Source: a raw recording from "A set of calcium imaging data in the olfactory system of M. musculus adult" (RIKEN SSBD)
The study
In vivo two-photon GCaMP imaging (variant not recorded) of the adult mouse olfactory system, from sensory neuron cell bodies to their axon terminals in olfactory bulb glomeruli and to mitral/tufted cells. The collection compares activity during nasal airflow and during odors at several dilutions.

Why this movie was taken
It is one of several repeat trials of field anterior2 at airflow rates 50, 100 and 200 (probably mL/min); this is rate 200, trial 4. It shows olfactory sensory neuron axon terminals in glomeruli. Both panels show the same 509 x 509 µm field (1.99 µm per pixel). Left, gray: fluorescence, lightly smoothed. Right: dF/F against the mean of 0-9 s, 4 µm blur: black no change, red +12%, yellow +32%, white +60% or more, blue -10%, cyan -20%. 104 frames, 0.429 s apart, 0.0 to 44.2 s, 3-frame running mean. Stimulus times are not recorded; an onset near 13 s is only inferred from sampled trials of the series, and no offset is given. No breathing trace, motion correction or bleaching correction. The scan cannot resolve sniffs; fast flicker or banding may be aliasing. The recording was not chosen for its content and may be uneventful.

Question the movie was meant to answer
Does fluorescence in the sensory axon terminals change during nasal airflow at this rate, and if so where and when?

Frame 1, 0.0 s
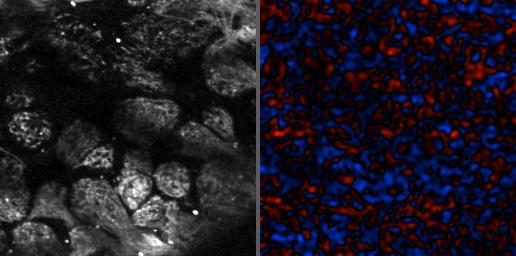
Olfactory sensory neurons end here in the glomeruli of the olfactory bulb, where their GCaMP-filled axon terminals form rounded, mottled territories, mostly about 50-120 µm across. The dark gaps between them probably hold unlabelled juxtaglomerular cells, glia and vessels, and the streaky strands running into some glomeruli look like incoming axon bundles. From other work, each neuron expresses one odorant receptor type, and axons sharing a receptor converge on the same few glomeruli, so each territory reads out one receptor channel. Spikes arriving at the terminals open calcium channels, and the calcium that GCaMP reports drives glutamate release onto mitral and tufted cells, with local GABA and dopamine able to restrain it. Many of these neurons also respond to air pressure through their cAMP cascade, so the trial asks whether airflow alone recruits particular glomeruli.

At this moment the terminals appear to be at baseline. The dF/F map holds only small, weak rises and falls that do not follow glomerular outlines, and its faint horizontal banding could be scan aliasing or slight motion. Some glomeruli are brighter than their neighbours in raw fluorescence, but that may reflect GCaMP level, axon density or focal depth as much as resting calcium, so it does not identify active channels.

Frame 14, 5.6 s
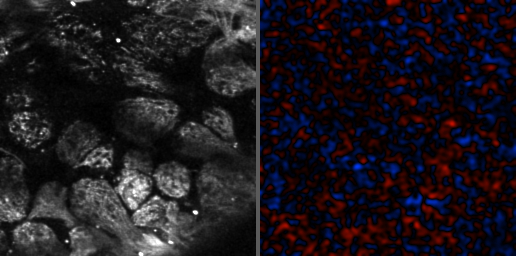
The sensory terminals remain at rest overall, with no coordinated calcium rise across the glomeruli. Most dF/F patches are weak, change from frame to frame and cross glomerular borders, and the raw fluorescence of the axon territories looks unchanged.

One small glomerulus, just below the brightest one in the cluster, is a possible exception. Patches of its terminals sit 10-20% above their mean at about 0.9-1.7 s, but the whole territory averages only about 3% up, then about 3% down by 3.9 s, with a patchy dip still there at 5.6 s. That is roughly twice its usual scatter, so noise is hard to exclude. Axons sharing a receptor could do this if a brief burst of spontaneous or breathing-driven spikes loaded their terminals with calcium that was then cleared. A slight focal shift could look the same, and because this period is part of the 0-9 s reference, the dip need not mean suppression. This precedes the inferred onset near 13 s, so it offers no evidence of an airflow response.

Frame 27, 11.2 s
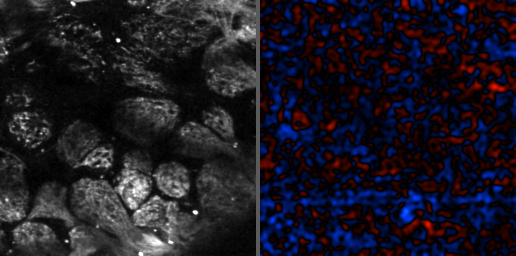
The sensory terminals still show no coordinated calcium rise before the inferred airflow onset, and raw fluorescence and glomerular outlines look unchanged. By 11.2 s a weak dip runs as a horizontal band through several lower glomeruli and the gaps between them. Separate receptor channels would not be expected to fall along scan lines, so small tissue motion or aliased breathing or pulse is more likely than shared suppression of transmitter release.

Two local dips are more persistent. In the isolated, coarsely mottled glomerulus, part of the axon territory is roughly 10% low from 6.4 s onward, and a small rise sits beside it from about 9.4 s. Fewer arriving spikes could lower calcium there, but axons sharing a receptor should tend to change together, so the split favours slight displacement of bright terminals. The small glomerulus noted earlier is low again at 11.2 s, also beside a rise, which makes a focal or lateral shift likelier there than a cleared calcium burst.

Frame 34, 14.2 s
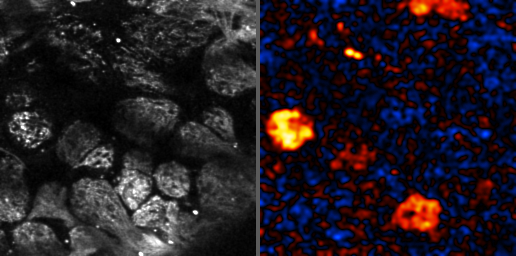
Sensory axons feeding a few glomeruli have begun to load with calcium, while most neighbours stay near baseline. The small glomerulus below the brightest one shows a weak rise at 13.3 s. By 13.7 s it and the isolated, coarsely mottled glomerulus are clearly up, and by 14.2 s they average about 14% and 26%, with the strongest patches near 20% and above 40%. Two territories at the anterior2 field's edge and a pair of spots among the scattered punctate axons join, and a small mottled glomerulus nearby is starting weakly, near 4%. Running averaging blurs every onset alike, so the order is usable: the small glomerulus reaches half its early peak first, and the field-edge terminals lag by about half a second or more.

Unlike tissue motion, these rises largely fill glomerular outlines with one sign. Probably, neurons sharing certain receptors are firing together and opening terminal calcium channels. Timing fits airflow near 13 s, and the same territories rise at 13.3-14.2 s in three repeat trials at this rate, so the event is locked to the trial rather than spontaneous. Pressure sensing, trace odorants in the air or a changed sniff could each drive it.

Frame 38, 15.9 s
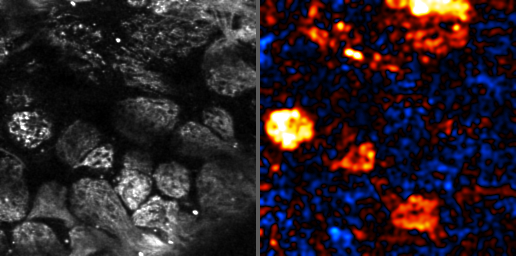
Sensory input is spreading to more receptor channels and building at different speeds, while most glomeruli stay near baseline. Terminals in the isolated, coarsely mottled glomerulus reach about 40% on average by 15.0 s, with spots at 60% or more, and hold there; those at the field's edge climb to the same level by 15.9 s. The small glomerulus below the brightest one instead peaks near 16% at 14.6 s and holds just under that. The small mottled glomerulus, only starting before, now clearly responds, slowly reaching about 14%, with spots above 20%. Just inside the field's edge, a patch of the streaky axon meshwork joins from about 14.6-15.0 s. It could be a loosely packed glomerulus or axons still on their way to one.

Calcium held for over a second fits continued firing, probably across several breaths, better than one brief burst. Late or slow channels may have less sensitive receptors, while the early plateau could reflect receptor adaptation or presynaptic inhibition by GABA and dopamine.

Calcium may also be falling in two places: terminals cut by the field's margin, level with the scattered axons, are about 7% low, and a compact lower glomerulus has just started down, near -6%. Other dips are too weak and patchy to suggest suppression.

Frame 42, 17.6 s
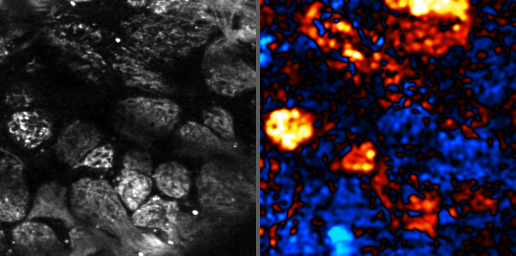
Sensory input now holds in some receptor channels while fading in another. Terminals at the field's edge stay near 41%, those in the isolated, coarsely mottled glomerulus ease only from 41% to 38%, and the small mottled glomerulus pauses at about 16-18%, so firing in these channels is probably still replacing cleared calcium. The streaky meshwork inside the field's edge fills in more evenly, and the neighbouring scattered axons show a broader rise, suggesting slower recruitment there.

The small glomerulus below the brightest one declines from 14% to about 7% and breaks into patches. Receptor adaptation or presynaptic inhibition could do this, but one half falls back to baseline while the other stays near 12%, and a rise along one margin of the brightest glomerulus suggests some tissue displacement too.

In the compact lower glomerulus, fluorescence drops across the whole visible territory to about -20%, starting roughly 2 s after the first channels rose. Its internal texture stays the same while it dims, and in repeat trials the same glomerulus dips with the same delay, which makes drift or bleaching unlikely. Terminal calcium has therefore probably fallen, from reduced spontaneous firing or terminal inhibition. The terminals cut by the field's margin dip as well, to about -12%. Weaker dips of 3-7% over the large oval glomerulus and its neighbours remain ambiguous.

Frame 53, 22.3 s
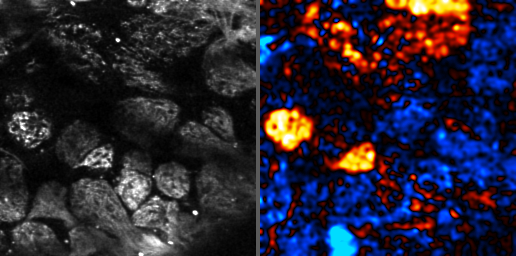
Sensory input keeps diverging between receptor channels. Terminals in the small mottled glomerulus pause near 15% at 18 s, then climb to about 27% across nearly their whole outline, with spots above 40%. The rise has lasted about 8 s in all, much longer than GCaMP's usual rise, so firing is probably still building over successive breaths. Cells with less sensitive receptors could be joining, or presynaptic inhibition easing. The small glomerulus below the brightest one averages back to baseline, one half below it and a thin marginal strip above it. Adaptation or terminal inhibition could cause the loss, but in repeat trials at this rate its response ranges from a similar fade to one sustained until about 23 s, so the fade is not a fixed property of the receptor, and the split suggests some displacement.

The isolated glomerulus and those at the field's edge sag to about 34%, mostly by 19.7 s for the isolated one, then stay high. Partial receptor adaptation fits this, and the drive has probably not ended. The nearby streaky meshwork strengthens modestly.

The compact dip in the lower glomerulus nearly doubles in area at about -20% or below, and the one at the field's margin reaches about -15%. Sharp local limits argue against uniform bleaching and favour reduced spontaneous firing or terminal inhibition. Glomeruli do carry ongoing activity that airflow and spontaneous sensory firing maintain [PMC13116878], so there is a baseline to lose.

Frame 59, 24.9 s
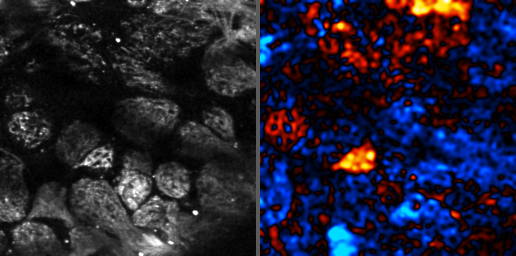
Sensory input to the isolated, coarsely mottled glomerulus is shutting down. Its terminals hold above 30% through about 23.2 s, then fall across the whole territory to a patchy 4% by 24.9 s, and raw fluorescence dims with them. Firing has probably dropped sharply, leaving pumps and exchangers to clear terminal calcium; a drop over 1-2 s is plausible for clearance plus GCaMP's slow decay. The streaky meshwork and scattered axons weaken over the same period, and in repeat trials most of the active channels also lose half their signal at about 23-25 s. A shared cause such as airflow ending near 23 s, after about 10 s, is therefore likely, though the offset is unrecorded.

Other channels lag. The small mottled glomerulus peaks near 28% at 23.2-23.6 s and eases to about 21% by 24.9 s, while the field-edge terminals fall from 34% to 25%. Odorant lingering in mucus, prolonged receptor signalling or slower clearance could explain this.

The small glomerulus below the brightest one now falls below its early reference, to about -8% overall and -13% in one half. Adaptation or presynaptic inhibition could contribute, but repeat trials show no comparable undershoot, so displacement or an elevated early reference becomes more likely. The compact lower dip persists almost unchanged, so it outlasts the isolated glomerulus's input.

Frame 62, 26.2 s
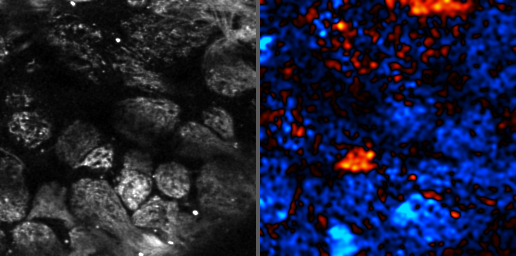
Sensory input is now withdrawing from all the strongly active channels, each at its own pace. Terminals in the isolated, coarsely mottled glomerulus lose their remaining signal, breaking into small patches around baseline by 25.7-26.2 s. The streaky meshwork thins to scattered spots. The small mottled glomerulus drops from about 21% to 13%, and the field-edge terminals halve, from 25% to 12%, so the drive has probably ended or weakened for them too. Their later, slower decline suggests lingering receptor signalling or residual firing, since GCaMP decay alone should be similar across channels.

The small glomerulus below the brightest one dips over more of its area, averaging about -12%, with part of it near -20%. A rise stays along its upper margin and on a bright punctum nearby, so displacement probably contributes alongside any presynaptic inhibition. Weak dips of around -5% also cover most of the unresponsive glomeruli. Reduced spontaneous firing could cause this, but bleaching or focal drift fits such a widespread change equally well. The compact lower glomerulus stands apart, still near -16% with sharp limits.

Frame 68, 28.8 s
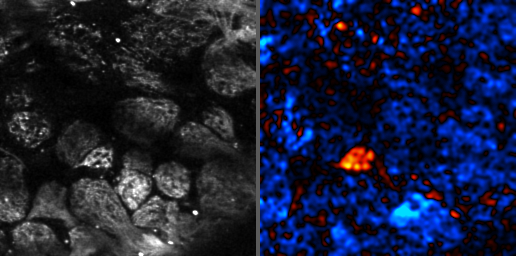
Only one receptor channel now stays clearly active. Terminals at the field's edge lose their remaining calcium steadily, reaching scattered spots near baseline by about 27.9 s. The small mottled glomerulus instead stops falling and holds about 11-13% across its outline through 28.8 s, so my earlier picture of withdrawal from every active channel was too broad. GCaMP decay alone should not stall there while neighbours clear. Probably, lingering odorant or slow receptor shut-off keeps these neurons firing, though slow local calcium clearance or displacement could add to the signal.

The compact dip in the lower glomerulus eases steadily from about -16% to -8%, passing -12% at 27.5 s. Such reversal argues against bleaching, and in repeat trials the dip lifts over the same few seconds, which fits spontaneous firing returning or terminal inhibition lifting after the drive fades better than tissue happening to settle. The dip at the field's margin lifts little, staying near -12%. The small glomerulus below the brightest one averages about -12%, locally near -20%, still beside a marginal rise. The isolated glomerulus slips patchily to about -4%, but the unresponsive glomeruli sit as low, so this is no sure undershoot.

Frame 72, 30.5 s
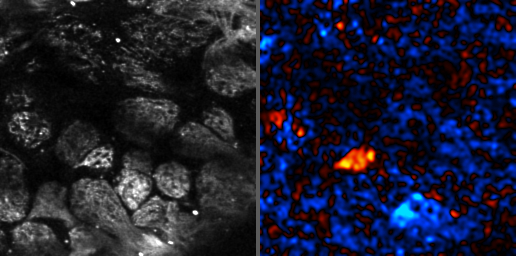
Sensory input persists in a single receptor channel and even rebuilds slightly. Terminals in the small mottled glomerulus rise from about 13% to 16% by 30.0 s and hold 15% at 30.5 s, several seconds after the isolated glomerulus fell. Continued firing, from lingering odorant or slow receptor shut-off, remains the likeliest explanation, since passive calcium clearance should have kept lowering the signal. The calcium signal shifts slightly toward one pointed end of the glomerulus, and unresponsive neighbours lift by 1-2% too, so a little displacement or a shared change may add to it.

The compact dip in the lower glomerulus continues to lift, from -8% to -4%, as if its resting activity were nearly restored. The weak dips over the large oval glomerulus and several unresponsive neighbours also partly fade. Bleaching would not reverse, so returning spontaneous firing or tissue settling explains this better. Settling has some support: a thin rise along the brightest glomerulus's margin disappears by 29.2 s.

In the isolated glomerulus, a small patch of roughly 10-20% grows at its outer side from about 29.2 s, beside remaining dips, while the territory averages near zero. This split resembles its pre-stimulus pattern and favours displacement over renewed input. The small glomerulus below the brightest one stays at about -11%, so its decline has not recovered with the others.

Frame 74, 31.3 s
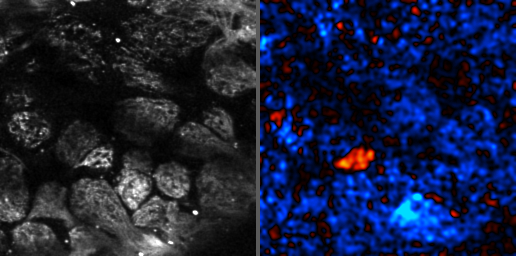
Sensory input to the one channel still active appears to ease again. Terminals in the small mottled glomerulus slip from about 15% to 10% by 31.3 s, fading most at the two strongest spots while the outline stays filled. Unresponsive glomeruli fall by 1-4% over the same second, so up to about half of this step may be shared with the whole field. The remainder fits firing that slowly wanes as lingering odorant clears or receptor signalling shuts off, with calcium pumps catching up, although the step is small.

The recovery I described in the unresponsive glomeruli was short-lived: weak dips return over the large oval glomerulus and its neighbours and spread across much of the field by 31.3 s, to about -5%. So broad a swing in under a second, across many receptor channels, more likely reflects slight focal movement or blood-volume change than shared loss of spontaneous firing.

The small glomerulus below the brightest one averages about -13%, with part near -20%, still beside its marginal rise. The outer rise in the isolated glomerulus shrinks, giving no sign of renewed input there.

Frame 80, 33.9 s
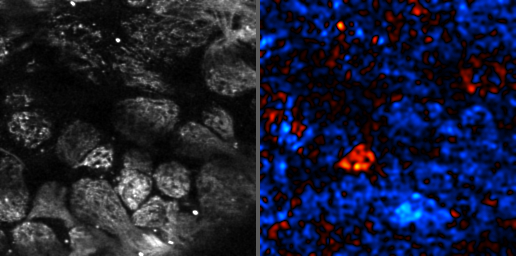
Terminals in the small mottled glomerulus, still the only clearly active channel, keep their calcium at about 8-10% through 33.9 s, so the easing I described at 31.3 s has stalled rather than continued. Most neighbours sit about 4-6% below their own reference, so the contrast with them is larger than that figure. Signal fades at the pointed end while a lower spot strengthens to about 16%. Low, continued firing still fits, with slow local clearance or a little displacement redistributing the signal.

The compact lower glomerulus is back at its reference, near -1%, so its resting calcium has probably been restored while most of its neighbours stay slightly low.

The small glomerulus below the brightest one begins to recover, from about -13% to -10% overall, its strong dip shrinking from about 33.0 s. Returning spontaneous firing or fading presynaptic inhibition could do this, but the thin rise along its margin vanishes too, favouring some tissue settling.

In the large round glomerulus beside the converging axon bundles, patches of about 10-15% emerge from 33.0 s, but the territory as a whole only returns to zero. This does not establish delayed input, especially as dips across the upper field lift at the same time, while lower glomeruli stay slightly low.

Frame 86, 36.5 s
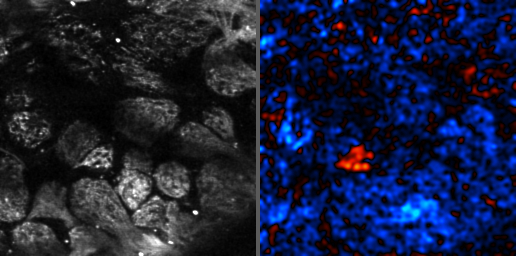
Low-level sensory input continues in one receptor channel. Terminals in the small mottled glomerulus hold about 7-9% across most of their outline, against neighbours mostly near -3 to -6%, and their strongest lower spot fades only by 36.5 s. With the isolated glomerulus cleared more than 10 s ago, GCaMP decay alone is unlikely to explain this. Residual firing from lingering odorant or slow receptor shut-off remains likelier, though slow local clearance or displacement could contribute.

The recovery I described in the small glomerulus below the brightest one does not go further: the territory stays near -9 to -10%, and its deeper half only swings from about -10% at 34.8 s to -13% at 35.6 s. The isolated glomerulus also loses much of its outer rise as it dips to about -5% overall and -8% in its inner part. Becoming more one-signed fits reduced spontaneous firing or terminal inhibition after strong activity somewhat better than before, but many unresponsive glomeruli are equally low, so slow focal drift or another shared change remains possible.

The patchy rise in the large round glomerulus breaks up by 34.8 s and only partly returns, with no net change, so it still gives no sound evidence of delayed input.

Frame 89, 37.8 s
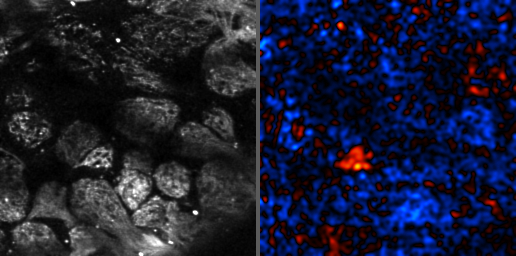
Low-level sensory input persists in one receptor channel without visible change. Terminals in the small mottled glomerulus stay about 8% up across their outline, and the lower spot that had faded by 36.5 s brightens again, which could be slight displacement, since the territory's mean does not rise. A signal that stalls so long after the other channels cleared still fits residual firing better than passive calcium clearance.

The small glomerulus below the brightest one eases from about -10% to -7%, the isolated glomerulus from -5% to -2%, and most unresponsive glomeruli lift by 1-3% with them. So widespread a shift, with small rises appearing along other glomerular margins, makes tissue settling or a blood-volume change likelier than spontaneous firing returning in each channel.

The isolated glomerulus is split again, its dip weakening as a small rise emerges inside, so the one-signed suppression I favoured at 36.5 s now looks less secure. The large round glomerulus shows slightly stronger but still patchy rises, averaging about 1%, which do not establish delayed input.

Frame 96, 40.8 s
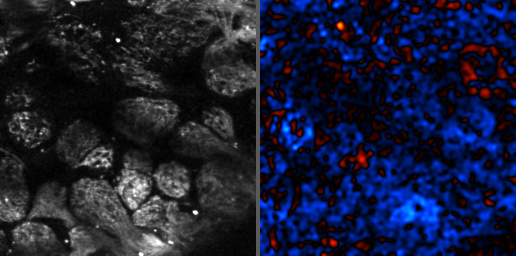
The last active receptor channel is finally losing its sensory input. Terminals in the small mottled glomerulus hold about 8% through 38.2 s, then fall to 5% by 39.1-39.5 s and about 1% by 40.8 s, as the strong lower spot drops from about 15% to 2%. A plateau followed by a fall over about 2-3 s fits firing that has now dropped, with calcium clearance and GCaMP decay following, better than one slow passive decay from the stimulus. Lingering odorant may have cleared or receptor signalling shut off, though a small part of the fall could come from dips spreading across the lower field.

The small glomerulus below the brightest one dips slightly more broadly again, to about -9%, and the isolated glomerulus is mostly low once more, near -3%. Both fit reduced spontaneous firing, terminal inhibition or focal drift, and neither stands far below the unresponsive glomeruli.

In the large round glomerulus, the weak rise forms an incomplete ring around an unchanged centre with no net change, which favours a focal shift over delayed input.

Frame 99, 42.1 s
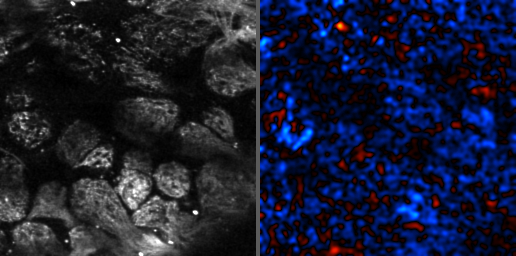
Sensory input across the glomeruli is now close to its pre-airflow level, and no new receptor channel becomes active. Terminals in the small mottled glomerulus average about zero through 42.1 s, with only a faint patch left, so the fall that ended their plateau is complete. A few axons may still fire, but so small a remnant could equally be slow calcium clearance or slight displacement.

The small glomerulus below the brightest one loses part of its broad dip, from -9% to about -5%, leaving deeper patches with small rises beside them. The isolated glomerulus stays low along its lower side, near -4% overall, while a rise grows at its outer side. Neither pattern fits uniform terminal inhibition, so displacement probably contributes to both. Weak dips thin across the lower field too, which points to a shared tissue or blood-volume change.

In the large round glomerulus, the incomplete ring breaks into fragments, further weakening the case for delayed input.

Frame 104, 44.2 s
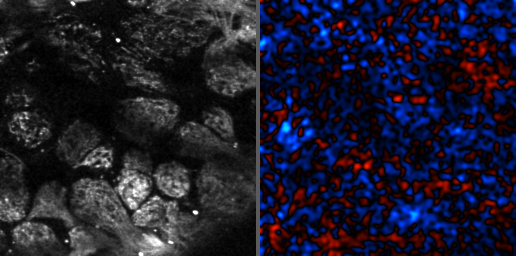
Sensory input ends the trial near baseline. In the small mottled glomerulus, patches of 10-20% widen at 42.9-43.8 s, but the territory gains only 3-4% on average, while unresponsive glomeruli lift by about 1-2% over the same seconds. A few axons may still fire, although slight displacement or the shared lift could explain most of this.

In the large round glomerulus, a patchy rise covers more of the territory from 42.9 s but averages only about 2%. It does not establish delayed input, because weak rises also spread in horizontal bands across several lower glomeruli and the gaps between them, as motion or aliasing would. The isolated glomerulus and the small one below the brightest still average about -4 to -5%, unresolved between inhibition and drift.

Overall, this trial shows calcium rising in a few receptor channels from about 13.3 s, mostly fading between 23 and 28 s, with one lasting to about 39 s. It also shows fluorescence falling in a compact lower glomerulus from about 15.5 s and recovering by about 30-33 s. Repeat trials of this field show rises and this fall at matching times, so they are probably tied to the airflow. That does not separate pressure from odorants or sniffing.

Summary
Olfactory sensory axons sharing one receptor type converge on the same glomeruli, so terminal calcium reports each channel's spike input and gates its transmitter release. Until about 13 s the terminals showed no coordinated rise. From 13.3-14.2 s, calcium rose in a few territories while most stayed near baseline. The isolated, coarsely mottled glomerulus and terminals at the field's edge reached about 40% on average, with spots at 60% or more, then sagged to about 34%; the nearby streaky meshwork rose more weakly. The small glomerulus below the brightest one peaked near 16% at 14.6 s, faded to baseline by about 22 s and later fell below it. The small mottled glomerulus climbed slowly to about 28% by 23.2-23.6 s. A compact lower glomerulus instead lost fluorescence from about 15.5 s, to -20% or below, and recovered by about 30-33 s. The isolated glomerulus fell between about 23.2 and 24.9 s, and the field-edge terminals by about 27.9 s. The small mottled glomerulus held a plateau, about 8-16%, until about 38 s, and was near baseline by 41 s. Sustained firing, partial adaptation and presynaptic inhibition probably shaped these differences. Weak dips of about 5% elsewhere may reflect less firing, focal drift or blood-volume change.

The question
Yes for the change and its place and timing; only partly for the cause. Fluorescence changes in a minority of glomeruli. Frames from 13.7 to 15.9 s show the isolated glomerulus, the field-edge terminals, the small glomerulus below the brightest one and the small mottled glomerulus rising within their outlines, against a quiet map at 0.0 s. From 16.3 to 27 s one compact lower glomerulus is clearly reduced. By 28.8 s only the small mottled glomerulus remains clearly active; it persists at 36.5 s and is nearly gone at 40.8 s. In three repeat trials at this rate, and in one trial each at 100 and 50, the isolated glomerulus and field-edge terminals start at 13.7-14.2 s and most active channels fall from about 23 s, so the changes are probably tied to an airflow period of about 10 s. Breathing was not recorded, so pressure, trace odorants or altered sniffing all remain possible. The isolated glomerulus peaked at 35-49% at rate 200, 26% in the trial at 100 and 46% in the trial at 50, so these trials show no clear dependence on rate.

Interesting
1. The small mottled glomerulus takes about 9-10 s to peak and outlasts the isolated glomerulus by about 14 s. It peaks late, at 20-21 s, in two of the three repeats, with weaker tails, but early in the third. Its neurons may have slow receptor shut-off or a lingering ligand. I am confident of the timing in this trial, but not the cause. Compare filtered air with odorant pulses while recording its sensory neurons' cell bodies.

2. The small glomerulus below the brightest one responds early, fades while other channels remain active, then dips to about -12%. In one repeat it stays active until about 23 s, and no repeat shows the late dip. Receptor adaptation or GABA-B/D2 presynaptic inhibition could cause the fade, but would have to vary between trials; displacement makes the dip uncertain. Block these receptors, and add a calcium-insensitive reference fluorophore with motion correction.

3. A compact lower glomerulus loses fluorescence about 2 s after the others rise and regains it after they fade. The same dip, with similar delay and recovery, appears in all five other trials examined at three flow rates, and its internal texture is kept while it dims, so I am confident it is local and tied to the trial, and fairly confident it is a calcium drop. Glomeruli have basal activity maintained by spontaneous and airflow-evoked sensory firing [PMC13116878], and D2-like receptors inhibit sensory terminals presynaptically [PMC7304284], so either lost firing or lateral inhibition could act. Sham airflow, a reference fluorophore, recordings from its sensory neurons and local GABA-B or D2 block would separate these.

